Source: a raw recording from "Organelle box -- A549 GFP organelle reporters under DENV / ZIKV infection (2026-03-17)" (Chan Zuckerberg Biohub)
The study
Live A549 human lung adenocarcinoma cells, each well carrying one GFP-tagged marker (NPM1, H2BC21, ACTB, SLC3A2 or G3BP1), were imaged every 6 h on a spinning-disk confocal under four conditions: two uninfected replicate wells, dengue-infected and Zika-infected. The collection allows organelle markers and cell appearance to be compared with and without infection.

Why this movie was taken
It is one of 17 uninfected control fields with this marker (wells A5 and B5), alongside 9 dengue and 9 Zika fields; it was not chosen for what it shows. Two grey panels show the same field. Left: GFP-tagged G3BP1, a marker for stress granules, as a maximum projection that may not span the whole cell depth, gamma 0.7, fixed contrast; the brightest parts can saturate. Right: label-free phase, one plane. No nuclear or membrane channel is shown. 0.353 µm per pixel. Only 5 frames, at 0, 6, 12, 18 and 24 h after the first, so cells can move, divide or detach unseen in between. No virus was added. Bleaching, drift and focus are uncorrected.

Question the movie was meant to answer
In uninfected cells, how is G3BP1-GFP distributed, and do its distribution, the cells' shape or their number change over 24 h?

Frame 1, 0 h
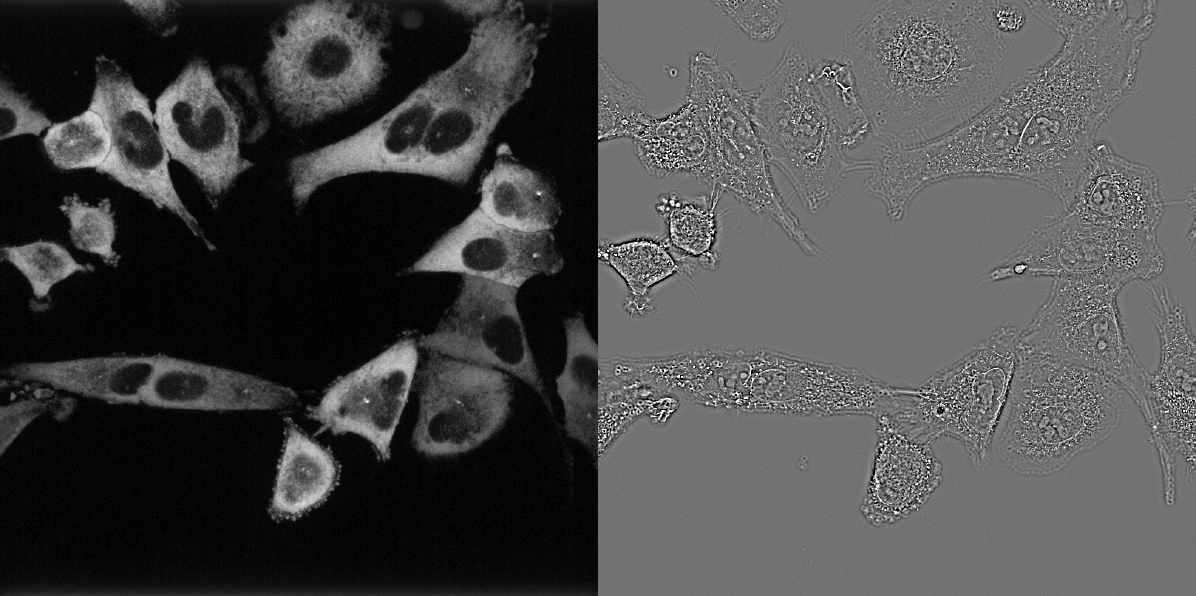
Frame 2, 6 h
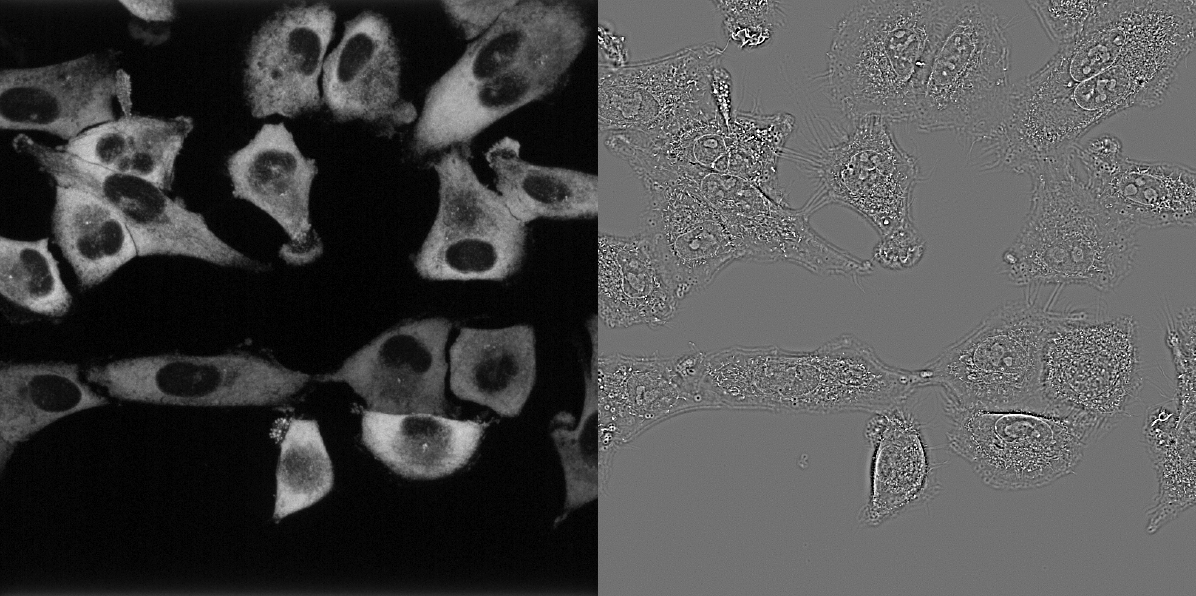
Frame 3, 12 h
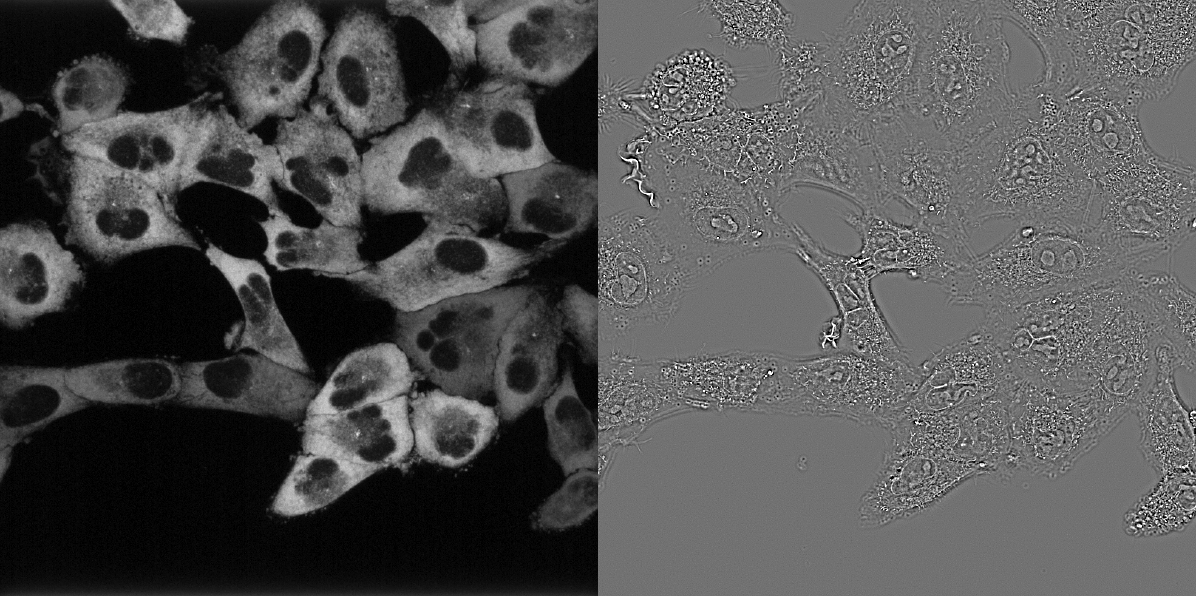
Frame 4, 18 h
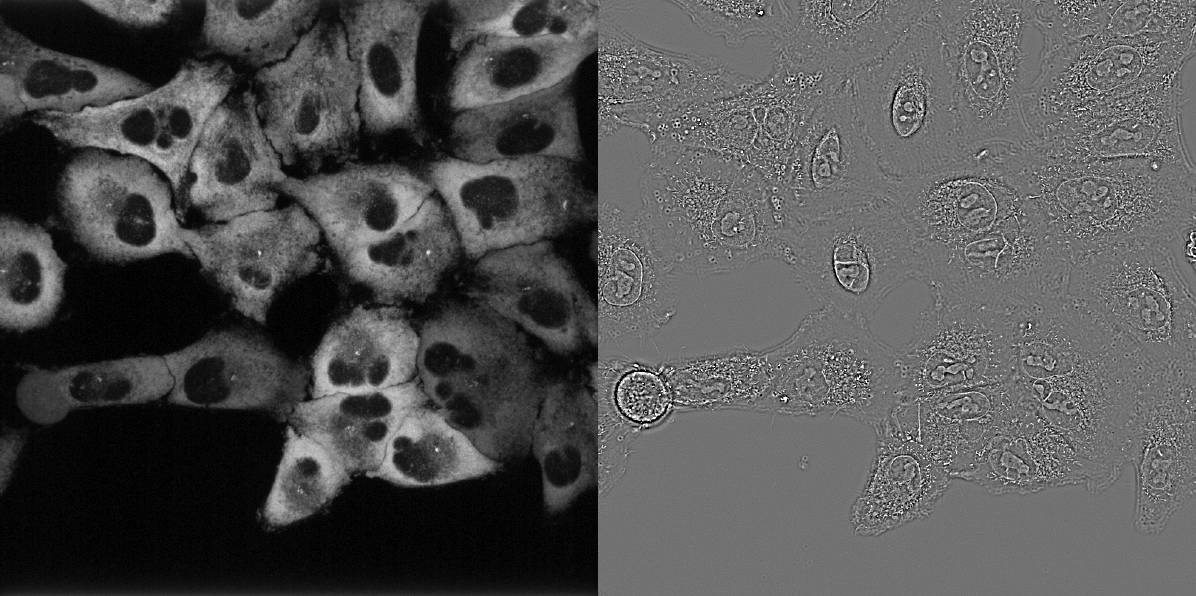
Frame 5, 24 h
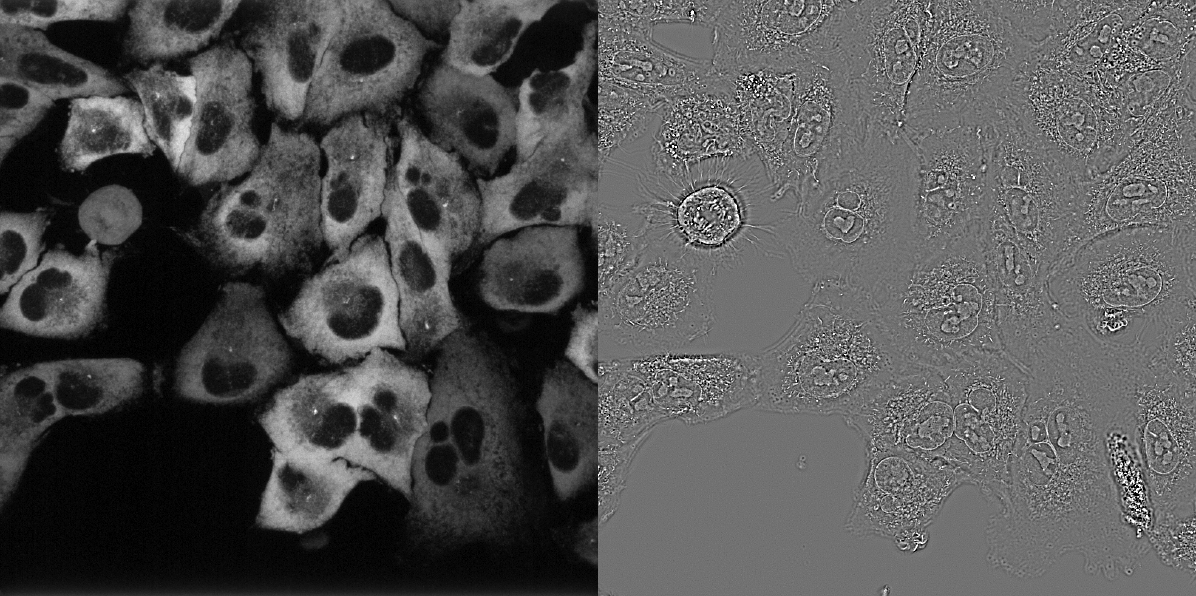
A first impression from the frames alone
Lobed, fragmented-looking nuclei become common after the first 12 h and persist. Oval nuclei dominate at 0 and 6 h, though lobed ones already exist; from 12 h many nuclei are notched, multilobed or accompanied by small separate dark ovals that resemble micronuclei. The dim cell by the bright group appears to keep separate lobes from 12 to 24 h, longer than normal nuclear reassembly after mitosis. Defective mitoses in imaged or tag-expressing cells, confinement as the layer flattens, or ordinary aneuploid A549 behaviour could explain it. Without a DNA label, the small ovals could also be vacuoles that exclude G3BP1. An uninfected baseline with changing nuclear shape matters for reading infected wells.

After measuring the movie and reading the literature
Lobed nuclei are common from the start
In four fields of uninfected lung-cancer cells, 23 of 44 nuclei already looked notched, lobed or split in the first fluorescence image, though that view exaggerates some notches, and a later rise is small and not firmly shown.

Not tested first: no DNA or lamin label, unimaged control or untagged control exists here, so neither the nature of the small bodies nor any cause can be shown.

The nucleus excludes G3BP1-GFP and appears as a dark shape. The first reader saw mostly ovals at 0 and 6 h and many lobed nuclei from 12 h. Lobed nuclei are real; the change over time is much weaker than stated.

In phase, the separate dark bodies of the dim cell and of an upper-left cell have envelope-like rims, touch along straight lines and in some cases hold nucleolus-like contents. Some small bodies look empty and could be micronuclei or vacuoles.

I scored 251 usable nuclei from four uninfected fields in two wells, shuffled, with time hidden. At 0 h 23 of 44 were non-oval. In the main field the counts were 5/10, 5/11, 14/19, 12/17 and 11/18. Pooled, early was 49/91 and late 116/160, nominal p = 0.004, but cells recur and fields share wells. Repeat scoring agreed (kappa 0.80) but gave 32/60 and 41/60, p = 0.13. Separate bodies went from 18/91 to 47/160, p = 0.10. Automatic solidity, which separates lobed from oval nuclei (AUC 0.73-0.79), was flat. The upper-left cell appears multi-bodied at 6, 12 and 18 h, so persistence is not confined to later frames.

The maximum projection could produce part of this. Of GFP-lobed nuclei readable in phase, 13 of 21 looked smooth, and 2 of 13 of those scored as separate bodies; 3 of 20 ovals looked lobed. Phase gave lower fractions, 7/24 early and 15/30 late, p = 0.17. 'About half' is therefore a GFP figure and probably too high.

The simplest account is a line with irregular nuclei throughout. Against it, the first-pass rise survives adjustment for contrast, edge sharpness and area, and in the main field non-oval nuclei increase while smooth ones stay at 5-7. Divisions giving lobed daughters are possible but unseen in 6 h gaps.

The nearest paper opened, PMC11647624, scores lobulated nuclei in A549 under TGFβ; PMC8928808 follows nuclear shape in live A549. What remains is a rough baseline for these four fields. It warns against crediting lobed nuclei in infected wells to virus without matched scoring; I did not score those wells.

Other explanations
1. Visibility: flattening or projection changes how lobes appear. For: nuclear/cytoplasm ratio falls from 0.157 to 0.13 and median dark area rises from 153 to 195 µm²; 13 of 21 GFP-lobed nuclei look smooth in phase. Against: adjustment does not remove the visual rise. About 45% likely to contribute to the apparent rise.
2. Real rise from divisions between 6 and 12 h giving lobed daughters. For: in the main field detected candidates go from 12-13 to 18-21, non-oval ones from 5 to 11-14 with smooth ones steady; the first-pass pooled peak is at 12 h. Against: 6 h gaps hide mitoses, second pass p = 0.13, phase p = 0.17, solidity flat. About 25%.
3. Mitotic errors or micronuclei for the separate bodies. For: 11 of 13 readable such nuclei also look lobed or divided in phase; some persist. Against: no DNA label; increase not significant (p = 0.10). About 60% for some bodies.
4. Vacuoles excluding G3BP1. For: some small bodies look empty in phase (frame 5, x430 y200). Against: rims and nucleolus-like contents in others. About 20% for small empty ones, under 5% for large lobes.
5. Light damage, tag or crowding as main cause: untested; lobed nuclei already present at the first frame argue against filming as the main cause. About 10%. In MDCK, contact goes with regular nuclei, the opposite direction.

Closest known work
Nearest: PMC11647624 (passages opened): crumpled or lobulated nuclei scored in MDA-MB-231, MCF7 and A549; TGFβ raises A549 nuclear dysmorphia, largely prevented by vimentin loss. Same: lobulated nuclei in A549. Different: fixed, lamin B1 and DNA stained, TGFβ for 48 h, no time course; I did not see the untreated percentage as a number. What is left as new is only a rough baseline count and time course for this reporter line, from a projection.
PMC8928808 (passages opened): live, sparsely plated A549 with RFP-lamin-B1, nuclear curvature fluctuating over hours. Same: changing nuclear shape in live A549. Different: about lamin dilution at curved poles, not a lobed fraction.
PMC8534263 (passages opened): MDCK ZO-2 knockdown or isolated cells have lobulated nuclei; contacts linked to regular shape. Opposite in direction, different cell type.
PMC12978184 (passages opened): A549 G3BP1-GFP knock-in cells used for stress granules; passages read do not report lobulation.
PMC3206950 (abstract only): micronuclei from interphase nuclear budding; a possible mechanism, not tested here.

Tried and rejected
A fixed-ratio segmentation missed dim cells. Reconstruction-based segmentation found most nuclei but also gaps between cells, so it only proposed candidates and gaps were discarded by eye; its solidity was kept as a rough cross-check, and is noisy. Phase-only scoring was limited to 54 of 84 readable nuclei. Infected fields were viewed but not scored, because granules and dark bodies that could be vacuoles appear in them later. I had seen the frames before scoring, so blinding is partial, and both passes are by one scorer. Dim and border cells are under-represented.

